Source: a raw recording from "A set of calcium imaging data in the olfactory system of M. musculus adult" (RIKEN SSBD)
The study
Two-photon GCaMP imaging in the adult mouse olfactory system, from sensory neurons and their axon terminals to mitral/tufted (M/T) cells. The experiments compare activity during nasal airflow (natural breathing, artificial sniffing or continuous flow) and during odors at several dilutions.

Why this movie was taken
It is one of a series of short scans of the dorsal olfactory bulb in a living, anesthetized mouse, recording M/T cell dendrites in glomeruli with GCaMP3 (brighter when calcium rises). No odor is listed; sniff times and the airflow condition are unknown. Narrow strips are scanned fast to follow single sniff cycles. Both panels show the same 509 x 56 µm strip, 0.66 µm per displayed pixel (enlarged 3x). Top: gray fluorescence, fixed contrast, lightly smoothed. Bottom: dF/F against the mean of the whole movie, 5 µm blur: black no change, red +12%, yellow +32%, white +60% or more, blue -10%, cyan -20%. Thus blue means below the movie average, not necessarily inhibition. Detector offset was not subtracted, and motion and bleaching were not corrected. 120 frames, 0.061 s apart, 0.0 to 7.3 s.

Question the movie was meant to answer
Without a listed odor, does calcium in M/T dendrites change over time, and if so, where and with what timing across the strip?

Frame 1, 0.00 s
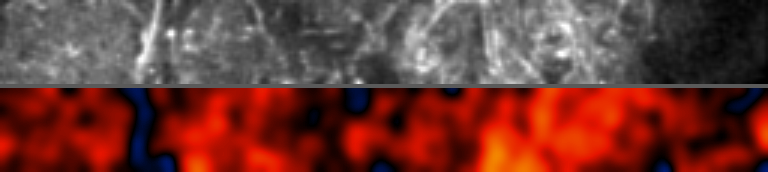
The strip crosses the glomerular layer of the olfactory bulb, where sensory axons carrying one receptor type converge on a glomerulus and release glutamate onto the apical tufts of its own mitral and tufted cells. Those tufts depolarize, calcium enters through voltage-gated channels and NMDA receptors, and GCaMP3 brightens. Periglomerular and short-axon cells shape this drive. In other work, nasal airflow alone can activate sensory neurons, partly through their mechanosensitivity (PMC8007577), so M/T calcium can follow breathing without an added odor. The scan asks whether that happens here, and whether neighbouring glomeruli share timing.

Labelled dendrites form rounded patches of fine neuropil, probably several glomeruli, with thicker processes running between them. Darker gaps probably hold unlabelled juxtaglomerular cells or vessels, and one end of the strip has little labelled neuropil.

At the start, signal in most of the neuropil is about 10% above its movie average, and averages about 17% in the densely labelled tufts nearer the dark end, with spots near 25%. The scan may have caught the M/T cells during an active phase, but even the sparsely labelled tissue is raised by about 5%, so uncorrected bleaching or another scan-start effect probably adds. The narrow below-average band along one thick dendrite may reflect slight tissue movement. Later frames must separate these possibilities.

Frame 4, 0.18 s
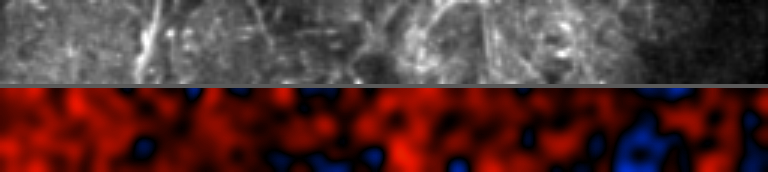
Signal is now falling back from its initial high along most of the strip, not only in the M/T tufts nearest the dark end. Those tufts hold about 17% above average through 0.06 s, drop to about 10% by 0.12 s and reach average by 0.18 s. The looping dendrites next to them climb from about 8% to 17% at 0.06 s and fall later, to about 5%, so they peak slightly after the tufts. The neuropil beside the thick dendrite drops from about 12% to 3% in the last step. Only the glomerular neuropil at the far end stays near 9%, so a uniform bleaching step cannot be the whole explanation.

The sensory drive to these tufts may be ending, letting pumps and exchangers clear calcium. In other cells GCaMP3 signals take over 200 ms to decay (PMC4630588), and in M/T tufts GCaMP3 returns to baseline slowly (PMC4429559). A fall this quick therefore suggests another contribution, such as tissue movement or a scan-start effect, and the sparsely labelled tissue also falls. The new below-average patch at its edge is probably noise on a dim baseline, not inhibition. A recurring rise would be needed to show breathing-linked activity.

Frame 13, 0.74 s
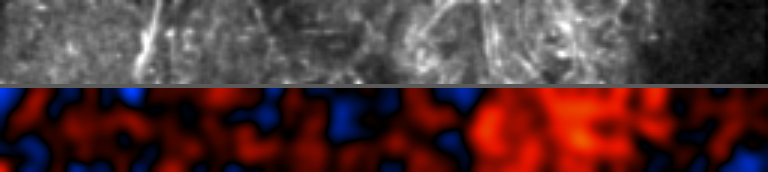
The M/T tufts beside the sparsely labelled end now show a recurring rise, the pattern the earlier notes were waiting for. Their signal is near average at 0.25 s, about 12% above it at 0.37–0.43 s, near average at 0.55–0.61 s, and back to about 12–15% at 0.74 s. With the opening high, this gives peaks roughly 0.36 s apart, or 2–3 per second. Anesthetized rodents breathe at about 2–4 per second (PMC7378796), so sniff-locked sensory input is plausible.

The tufts rise most, but they do not rise alone. At 0.37 s the looping dendrites gain about 7%, the far glomerulus 5%, and the sparsely labelled tissue 7–9%. At 0.55–0.61 s the looping dendrites and the neuropil beside the thick dendrite dip to about 5% below average. At 0.74 s the rise is better confined to the tufts. A rhythm shared so widely could be airflow driving several glomeruli, or breathing moving the tissue through the focal plane.

Each fall takes under 0.2 s. GCaMP3 could follow that only if tonic calcium kept the signal well above its resting level, so calcium and motion remain mixed. Without a sniff record, breathing itself is inferred.

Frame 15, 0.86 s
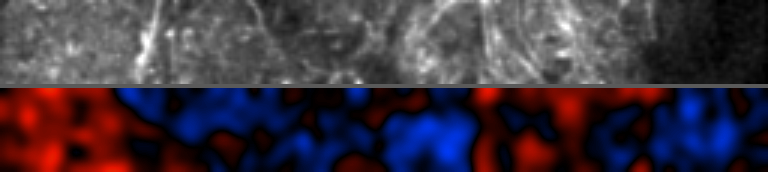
Calcium in the M/T tufts beside the sparsely labelled end is falling again, while the glomerular neuropil at the opposite end now rises. The tufts drop from about 12–15% above average at 0.74 s to a patchy 2–4% at 0.86 s, with a central band fading last. Over the same interval, the far neuropil climbs from about 2% to 8%, with patches near 13%, and this rise stops close to the thick dendrite, probably near a glomerular border. The looping dendrites slip to about 5% below average, which could be a trough between inputs rather than inhibition.

Opposite changes in separate patches rule out a common brightness shift. Glomeruli receiving different receptor inputs could peak at different phases of a sniff, as in other work. However, this far-end rise is a single event that follows the tufts by about 0.1 s, and tissue tilting through focus could also brighten one end as the other dims, so calcium and movement both remain possible.

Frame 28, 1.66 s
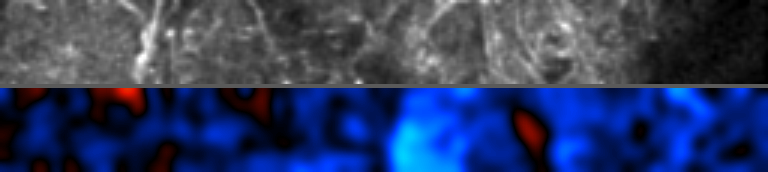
The rhythmic drive to the M/T tufts beside the sparsely labelled end continues but weakens. They rise again at 1.10 s, about 0.37 s after the last peak, to roughly 5–10%, then show a smaller, patchier rise near 1.41 s. By 1.66 s their outer part is about 8% below average and their inner part about 3% below. Successive sniffs may be recruiting less sensory input, through adaptation or presynaptic inhibition. The 1.10 s rise also reaches the neuropil beside the thick dendrite and the sparsely labelled tissue, by 4–6%, so part of it may be movement.

The far glomerulus peaks near 9% at 0.92 s and declines to near average by 1.23 s. This slower fall fits GCaMP3 clearance better than the tufts' quick swings.

The looping dendrites keep the same rhythm on a sinking baseline: they recover to about 3% below average at 1.10 s, then reach 13% below at 1.66 s, with patches near 20%. Their outlines dim in place, so they may be losing tonic excitation. A fine branch appears gradually beside the thick dendrite from 1.41 s, which shows a slow focal shift elsewhere, so inhibition cannot be inferred.

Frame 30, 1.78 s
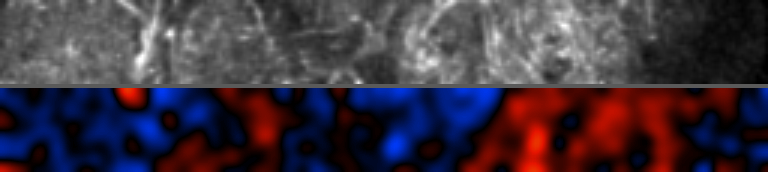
The M/T tufts beside the sparsely labelled end receive another pulse of apparent drive, climbing from about 3–8% below average to 6–7% above in 0.12 s, with patches at 10–15%. This comes about 0.37 s after the small rise near 1.41 s, so the rhythm has kept its period. The weakening described earlier is therefore not a steady run-down by adaptation; input strength, or tissue position, probably varies from cycle to cycle.

The rise is patchy at 1.72 s, strongest in the inner tufts along their oblique branches, and reaches most of the tuft region by 1.78 s, though least where it borders the looping dendrites. Two glomeruli with slightly different onsets could do this, but one frame of delay is weak evidence.

The looping dendrites recover from about 13% to 4% below average, arguing against lasting inhibition. The far glomerulus stays slightly below average. The edge of the sparsely labelled tissue rises too, by 0.12 s, so the pulse is strongest in the tufts without being confined to them, and breathing movement remains a possible contributor.

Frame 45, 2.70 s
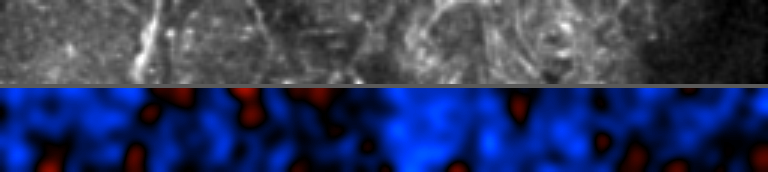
The pulses keep recurring about every 0.36 s, and each one spreads along the strip instead of staying in the M/T tufts beside the sparsely labelled end. At 1.84 s the tufts, looping dendrites, neuropil beside the thick dendrite and dim gap are all about 3–6% above average. The tufts rise again to about 8% at 2.15 s, and one frame later, at 2.21 s, the looping dendrites reach about 13%, with patches near 20%, before fading to average by 2.39 s. At 2.45–2.51 s the tufts reach 4–7% and the neuropil beside the thick dendrite 5%, peaking near 7% at 2.57 s. This order within a cycle fits neighbouring glomeruli responding at slightly different times to a shared sniff, or one tuft type clearing calcium later.

The far glomerulus does the opposite of its neighbours: it sinks to about 6% below average by 2.64–2.70 s while they are still active, a slow decline unlike the fast rhythm.

The sparsely labelled tissue also brightens at 2.21 s, and by 2.70 s nearly the whole strip is below average, the looping dendrites lowest at about 10%. So broad a rhythm weakens the earlier reading of drive confined to one or two glomeruli, and movement may contribute.

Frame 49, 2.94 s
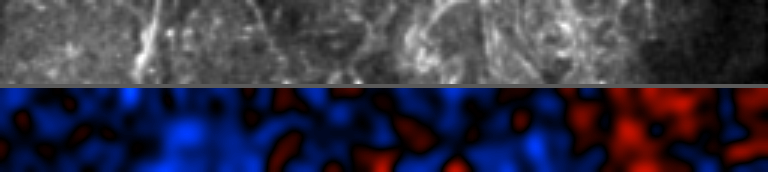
The M/T tufts bordering the sparsely labelled tissue receive another pulse of apparent drive, while the rest of the strip changes less. Small patches rise at 2.76 s, and by 2.82–2.88 s these outer tufts average about 6–7% above average, with patches above 10%. By 2.94 s the rise has retreated toward the dim side. It comes about 0.37 s after the tufts' rise at 2.45–2.51 s, matching the earlier rhythm, so a sniff could again be exciting them. The inner tufts, the neuropil beside the thick dendrite and the far neuropil remain about 2–5% below average, so this pulse is more local than the last two.

The sparsely labelled tissue brightens with the tufts at 2.88 s, although it shows few dendrites to carry a calcium signal. Light from nearby labelled processes, movement toward focus, or noise on a dim baseline could contribute there.

The looping dendrites go from about 10% below average at 2.76 s to nearly average at 2.94 s, one frame after the tufts peak. The same order at 2.15–2.21 s suggests that this is their own weak pulse riding on a low baseline.

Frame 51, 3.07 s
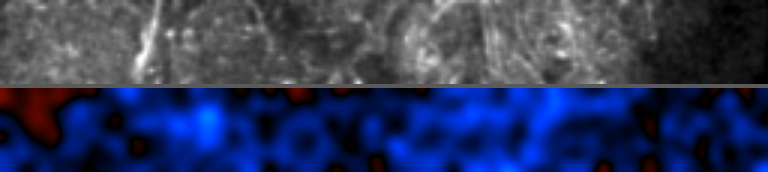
The pulse in the M/T tufts beside the sparsely labelled tissue ends, and most of the strip enters a trough. These tufts fade from roughly 10% above average to a weak, patchy elevation by 3.01 s, then fall slightly below average at 3.07 s. The looping dendrites slip back to about 10% below average, so their recovery at 2.94 s did not last. Sensory drive may be pausing between sniffs: this trough follows the one at 2.70 s by about 0.37 s, matching the earlier rhythm.

The sparsely labelled tissue loses its elevation in the same 0.06 s step as the last of the tuft signal. Calcium clearance reported by GCaMP3 should be slower and confined to labelled dendrites, so breathing movement or another shared brightness change probably contributes. The dendritic outlines change little, so any shift is small. Only a corner of the far glomerulus stays about 5% above average, too weak to count as a response, and nothing here demonstrates inhibition.

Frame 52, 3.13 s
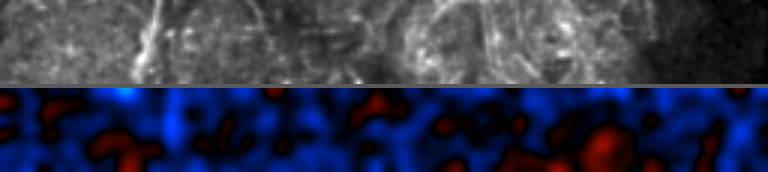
The M/T dendrites begin to leave the trough, and this step probably marks the start of the next cycle. The looping dendrites recover from about 6% below average to 2% below within 0.06 s, the tufts beside the sparsely labelled tissue return from 5–8% below average to near it, and a small patch in them reaches roughly 10% above. This comes about 0.25–0.3 s after the 2.82–2.88 s peak, so sensory input arriving with a new sniff could be starting to drive them, though one frame cannot establish that.

The recovery is uneven. The neuropil beside the thick dendrite remains about 4% below average, the far glomerulus stays slightly low, and the sparsely labelled tissue does not rise at all. That unevenness argues against a uniform brightness change. The slight elevation in the corner of the far glomerulus largely breaks up, confirming that it was not a sustained response. The labelled outlines stay in place, so any sideways shift is small, but the frames cannot exclude a slight change of focus. The next frames must show the tuft rise growing if calcium is responsible.

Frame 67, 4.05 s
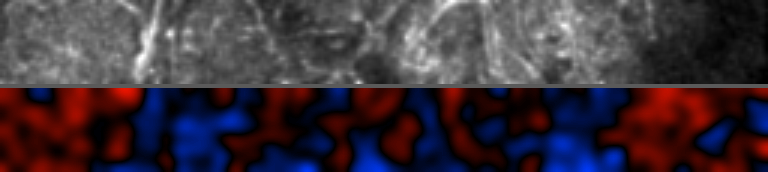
Three more pulses pass along the strip, and the looping dendrites take the largest share of one while the far glomerulus rises between pulses. At 3.19–3.25 s the outer tufts reach about 9% above average, with 5–7% in the looping dendrites and the neuropil beside the thick dendrite. The tufts fall about 5–6% below by 3.43 s. At 3.56–3.62 s the outer tufts rise again by about 5–6%, and the looping dendrites follow at 3.62–3.68 s with about 12%, patches reaching 19%. After a dip at 3.74 s, a weak rise of about 3% spreads over most of the strip at 3.93 s. The intervals are about 0.37 s, and the looping dendrites again peak a frame or so after the tufts, as at 2.15–2.21 s.

The far neuropil is raised by 3–4% at 3.31–3.43 s as the tufts fall, low during both later tuft rises, and back to about 5% at 3.98–4.05 s. Its 0.86 s rise was therefore not a one-off. Glomeruli driven at different sniff phases could produce this order.

At 3.98–4.05 s the tufts' outer edge and the sparsely labelled tissue rise too, so breathing movement may still contribute.

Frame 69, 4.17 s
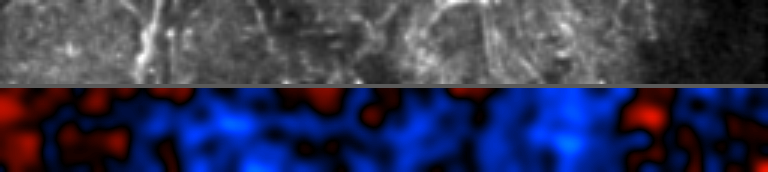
The M/T tufts beside the sparsely labelled tissue enter another trough, and this time most neighbouring dendrites join it. The low signal starts in the middle of the tuft region, about 10% below average by 4.11 s, and spreads to the inner tufts, about 6–7% below, by 4.17 s. The looping dendrites and the neuropil beside the thick dendrite go to about 5–6% below average. This trough follows the low at 3.74–3.80 s by about 0.37 s, so the rhythm persists, and sensory drive may be pausing between sniffs.

The far glomerulus fades more gradually, from about 5% above average to scattered patches near 3%, so its latest rise was brief. Staggered glomerular input could explain that delay.

The rise at the tufts' outer edge shrinks to a spot on the thin process there, which is too small to count as a tuft response. The main outlines barely move. A drop this broad within 0.06–0.12 s is quick for GCaMP3 unless calcium had been held well above rest, so movement may add to it, and the trough does not demonstrate inhibition.

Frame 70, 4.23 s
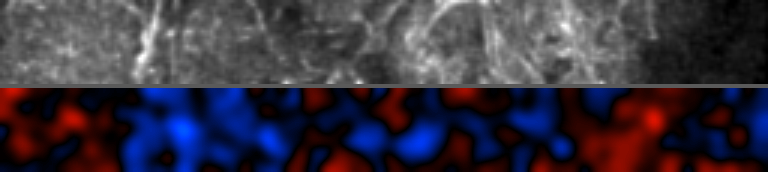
The M/T tufts beside the sparsely labelled tissue leave the trough and probably begin their next pulse. The tuft region nearest that tissue climbs from about 4% below average to 5% above in one 0.06 s step, the middle tufts return from 11% below to average, and the side facing the looping dendrites only recovers to a patchy, near-average signal. The onset comes about 0.3 s after the 3.93 s rise, so it fits the established rhythm and could mark sensory input arriving with a new sniff.

The looping dendrites also recover unevenly, to near average, but the neuropil beside the thick dendrite stays about 5% below average and the far glomerulus keeps only weak, scattered elevation. The recovery is therefore not a uniform brightness change. The labelled outlines stay in place, so a sideways shift cannot explain a 10% step, but a change of focus could still add to it. A calcium response should persist and fade over several frames.

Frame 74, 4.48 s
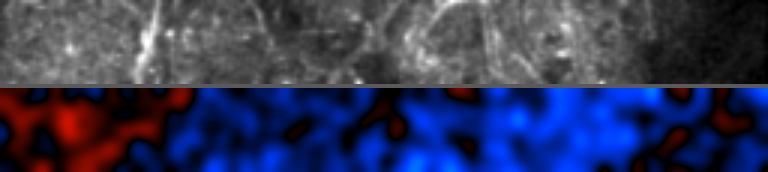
The M/T tufts beside the sparsely labelled tissue lose their brief drive and sink into a trough, while the far glomerulus becomes active out of step with them. The 4.23 s rise was therefore not the start of a growing pulse: it is already patchy by 4.29 s. The fall begins on the side facing the looping dendrites, includes those dendrites by 4.42 s, and leaves nearly all the tufts about 8–10% below average at 4.48 s, roughly 0.37 s after the 4.11 s trough. Spread over about 0.25 s, this decline fits calcium clearance better than the earlier single-frame drops.

The far neuropil is near or slightly below average at 4.29–4.36 s, then averages about 5% above, with patches near 10%, through 4.42–4.48 s, stopping near the thick dendrite as at 0.86 s. Coming about 0.4 s after its 4.05 s rise, this strengthens the case for glomeruli driven at different sniff phases. Opposite focal changes across a tilting tissue remain possible.

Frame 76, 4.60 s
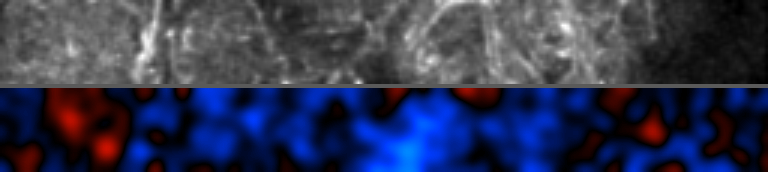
The M/T tufts beside the sparsely labelled tissue begin to leave their trough, while activity in the far glomerulus contracts to a smaller core. The tufts stay about 8–9% below average at 4.54 s, then recover unevenly by 4.60 s: the outer part comes close to average, while the side facing the looping dendrites remains about 5% low. This comes about 0.37 s after the brief 4.23 s rise, so the rhythm continues and a new sniff may be starting to drive them. The strongest spot, roughly 10% above average, is confined to the thin process at their outer edge, too small an area to represent a whole tuft.

The far neuropil keeps roughly 10% in the same core from 4.48 to 4.60 s as its surroundings fade and its average drops from 4% to 2%. That gradual retreat is compatible with calcium clearance from a locally driven tuft. The looping dendrites remain lowest, about 8% below average with patches near 14%, so they do not yet share the recovery.

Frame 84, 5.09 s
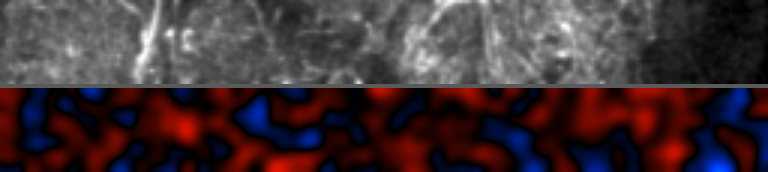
The far glomerulus and the M/T tufts beside the sparsely labelled tissue keep alternating, before a weak rise spreads along most of the strip. The tufts only reach about average at 4.66 s, with a small rise of 3–4% at their outer edge, then fall to about 5–6% below by 4.85 s. The far neuropil fades at 4.66 s and returns to about 5% at 4.78–4.85 s, roughly 0.37 s after its previous rise. Across three cycles, it has followed the tufts by about 0.1–0.2 s, so the lag is consistent. Glomeruli driven at different sniff phases could produce this, although tissue tilting through focus could repeat just as regularly.

The tufts rise again by about 3–5% at 5.03 s, on schedule. By 5.09 s, the looping dendrites go from about 9% below average at 4.97 s to 3% above, again one frame behind the tufts. A fine branch also comes back beside the thick dendrite, but it appears gradually, over more than one cycle, as it did after 1.41 s. It therefore marks a slow focal change, and does not show that movement made this pulse.

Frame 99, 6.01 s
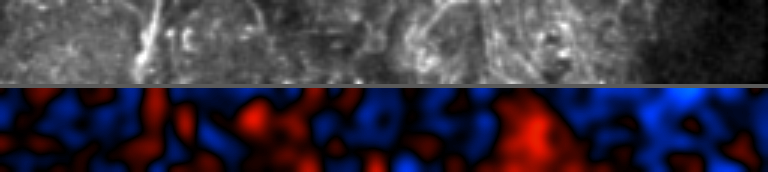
The looping M/T dendrites show a rise matching their opening high, making a local calcium rise more likely here than in earlier swings. They climb from about 5% above average at 5.28 s, while the neighbouring tufts are below average, to about 18% at 5.40–5.46 s, with patches of 22% or more. They still hold about 7% at 5.52 s and are near average by 5.64–5.71 s. Their outlines brighten in place and the sparsely labelled tissue gains only about 3%, unlike at 2.21 s, so broad movement fits this rise less well. A burst of glutamate from their sensory axons could produce it, but more than half of the fall comes in 0.06 s, fast for GCaMP3, so movement may add to the peak. The neuropil beside the thick dendrite joins with 6–8%, and the far glomerulus reaches about 6% at 5.46 s.

A second rise follows on schedule at 5.82 s, averaging about 12% in the looping dendrites, while the outer tufts are 8% below average. It is gone by 6.01 s, when the adjoining inner tufts reach about 10% in their core while the outer tufts remain low. The tuft region therefore probably contains separately driven parts, perhaps two glomeruli.

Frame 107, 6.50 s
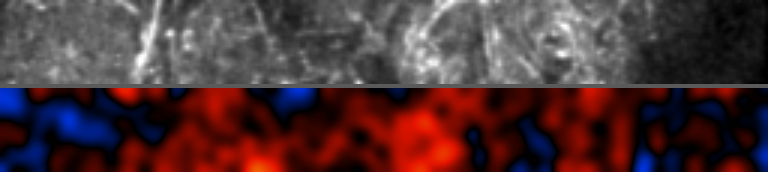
The M/T tufts, the looping dendrites and the neuropil beside the thick dendrite go through two pulses, with the far glomerulus largely left out. At 6.07 s the tufts reach about 10% above average, with patches of 15–20%, spreading outward from the inner part. At 6.13–6.20 s the looping dendrites carry about 13% as the tufts begin to fade. After a broad trough at 6.32 s, the outer tufts rise weakly at 6.44 s, and the looping dendrites follow at 6.50 s with about 11%. The looping dendrites also lagged by a frame or so at 2.21, 3.62 and 5.09 s, so the order is now well repeated. Neighbouring glomeruli excited at slightly different sniff phases could give it, as could tufts that clear calcium at different rates.

The neuropil beside the thick dendrite joins both pulses at about 9%, keeps a weak, patchy elevation through the trough, and in the second pulse rises first, from 6.38 s. It is probably a separately driven glomerulus. By 6.50 s the rise also crosses the dim gap, by about 4%, where few dendrites are labelled, so movement or light from neighbouring dendrites probably adds to it.

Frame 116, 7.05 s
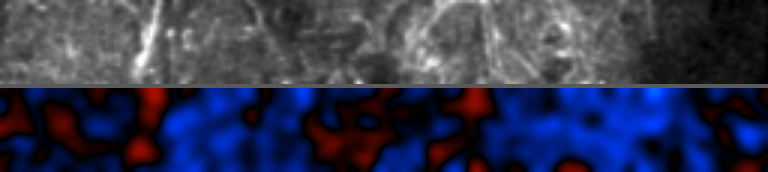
The M/T tufts beside the sparsely labelled tissue complete another cycle and fall back into a trough, while the looping dendrites peak later and fade more slowly. The looping dendrites reach about 14% above average at 6.56 s, when the tufts are already back to average, and still hold about 9% at 6.63 s, when the tufts are 4% below. They fade to a weak remnant by 6.75 s, a decline closer to calcium clearance, so a local response still fits them best.

A weaker pulse follows in the same order. The tufts rise by about 3–6% at 6.80–6.87 s, about 0.37 s after their last, the neuropil beside the thick dendrite by 4%, and the looping dendrites reach about 8% at 6.93 s. By 6.99–7.05 s the tufts are about 4–7% below average, so movement may still sharpen their fall. The neuropil beside the thick dendrite joins the trough by 7.05 s, weakening the case that it retains calcium between pulses.

The far glomerulus stays low or mixed, at most returning to average after each tuft pulse, so its earlier alternation with the tufts has become much weaker.

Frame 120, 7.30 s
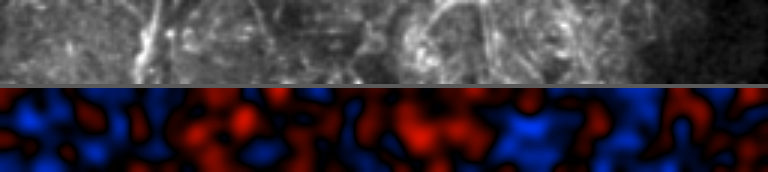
The M/T dendrites go through one last pulse, about 0.37 s after the 6.87 s rise, and again the looping dendrites outlast the tufts. Recovery begins patchily at 7.12 s. By 7.18–7.24 s the looping dendrites and a band in the middle of the tufts average about 5–7% above average, with patches at 10–12%, and the neuropil beside the thick dendrite joins with about 4% by 7.24 s. At 7.30 s the tuft signal has faded to average or below, while the looping dendrites and that neuropil still hold about 5% and 3%. The outermost tufts barely take part, and the far glomerulus recovers only from about 4% to 2% below average.

This order repeats 6.56–6.63 s, supporting glomeruli with different timing or calcium clearance.

Overall, the strip repeats one rhythm about every 0.36 s through some 20 cycles. It is strongest in the outer tufts and looping dendrites, weak in the far glomerulus and nearly absent in the thick dendrite. It is also present in sparsely labelled tissue. Sniff-driven input is plausible, but without a breathing record or motion correction it remains unproven.

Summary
In each olfactory bulb glomerulus, sensory axons sharing one receptor release glutamate onto M/T tufts. Calcium then enters the tufts and GCaMP3 brightens. Local interneurons shape this drive.

Nearly the whole strip began above its movie average (0.00 s) and settled by about 0.2 s. Two other strips of this series also start high, so bleaching or another scan-start effect probably contributes. The strip then repeated one regular rhythm, about every 0.36 s for some 20 cycles. Averaged over cycles, the outer tufts swung by about ±6%, the looping dendrites ±5%, and the inner tufts and the neuropil beside the thick dendrite ±3–4%. The far glomerulus swung by only ±1%, and the thick dendrite hardly at all. Single pulses reached 12–18% (0.37, 0.74, 2.21, 3.68, 5.40, 6.56 s). On top of this, the looping dendrites drifted from about 9% below average (1.1–1.8 s) to 9% above (5.2–5.5 s), and the far glomerulus sank near 2.6 s and recovered at 4–5.5 s. Rhythmic sniff-driven input could explain the pulses, but the sparsely labelled tissue shared them (±3%), so tissue movement or stray light probably contributed.

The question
Partly answered. Fluorescence in M/T dendrites does change without a listed odor, at about 2.8 per second, and neither uniformly nor with identical timing. The tufts lead, the looping dendrites peak about 0.04–0.08 s later in most cycles (2.15–2.21, 3.56–3.68, 6.07–6.13 s), and the far glomerulus, where measurable, about 0.12 s later (0.92, 4.05, 4.85, 5.46 s). Two other strips show the same frequency, so one steady clock, probably breathing or imposed airflow, paces them. In other work, M/T calcium locks to sniffs without odor in anesthetized mice, which breathe at 2–4 Hz (PMC7378796), and GCaMP3 in M/T tufts carries power at the breathing frequency before odor (PMC4429559). Calcium is therefore a good candidate. Dendrites mostly brighten in place, and the strip shifts sideways in this rhythm by only about 0.15 µm peak to peak, too little to cause the swings. But this shift shows that the tissue does move with the rhythm, and movement in depth was not measured. Locking to sniffs cannot be tested without a breathing record.

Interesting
1. The looping dendrites follow the tufts by 0.04–0.08 s in most cycles. They may receive input at a later sniff phase, clear calcium more slowly, or contain more mitral dendrites, since in other work mitral cells lock later than tufted cells (PMC7378796). Confidence is high for the lag, low for its cause. Record airflow, label mitral and tufted cells separately, and image a calcium-insensitive red marker.

2. Slow changes differ between glomeruli. The looping dendrites went from low to high over several seconds, brightening in place, while the far glomerulus took its own course. Tonic excitation or interneuron inhibition could be shifting. A fine branch beside the thick dendrite fades in and out over about 1.5–2 s, so slow focal drift is real too. Confidence is moderate that a local change occurred, low for its cause. Longer motion-corrected recordings with glutamate imaging and local receptor blockers would help.

3. The inner and outer tufts share one rhythm and phase but differ in strength from pulse to pulse (1.78, 2.88, 6.01 s). They may be two glomeruli with similar timing, or compartments of one. Confidence is low. Map glomerular borders with labelled sensory axons and a z-stack, then compare responses to an odor panel.

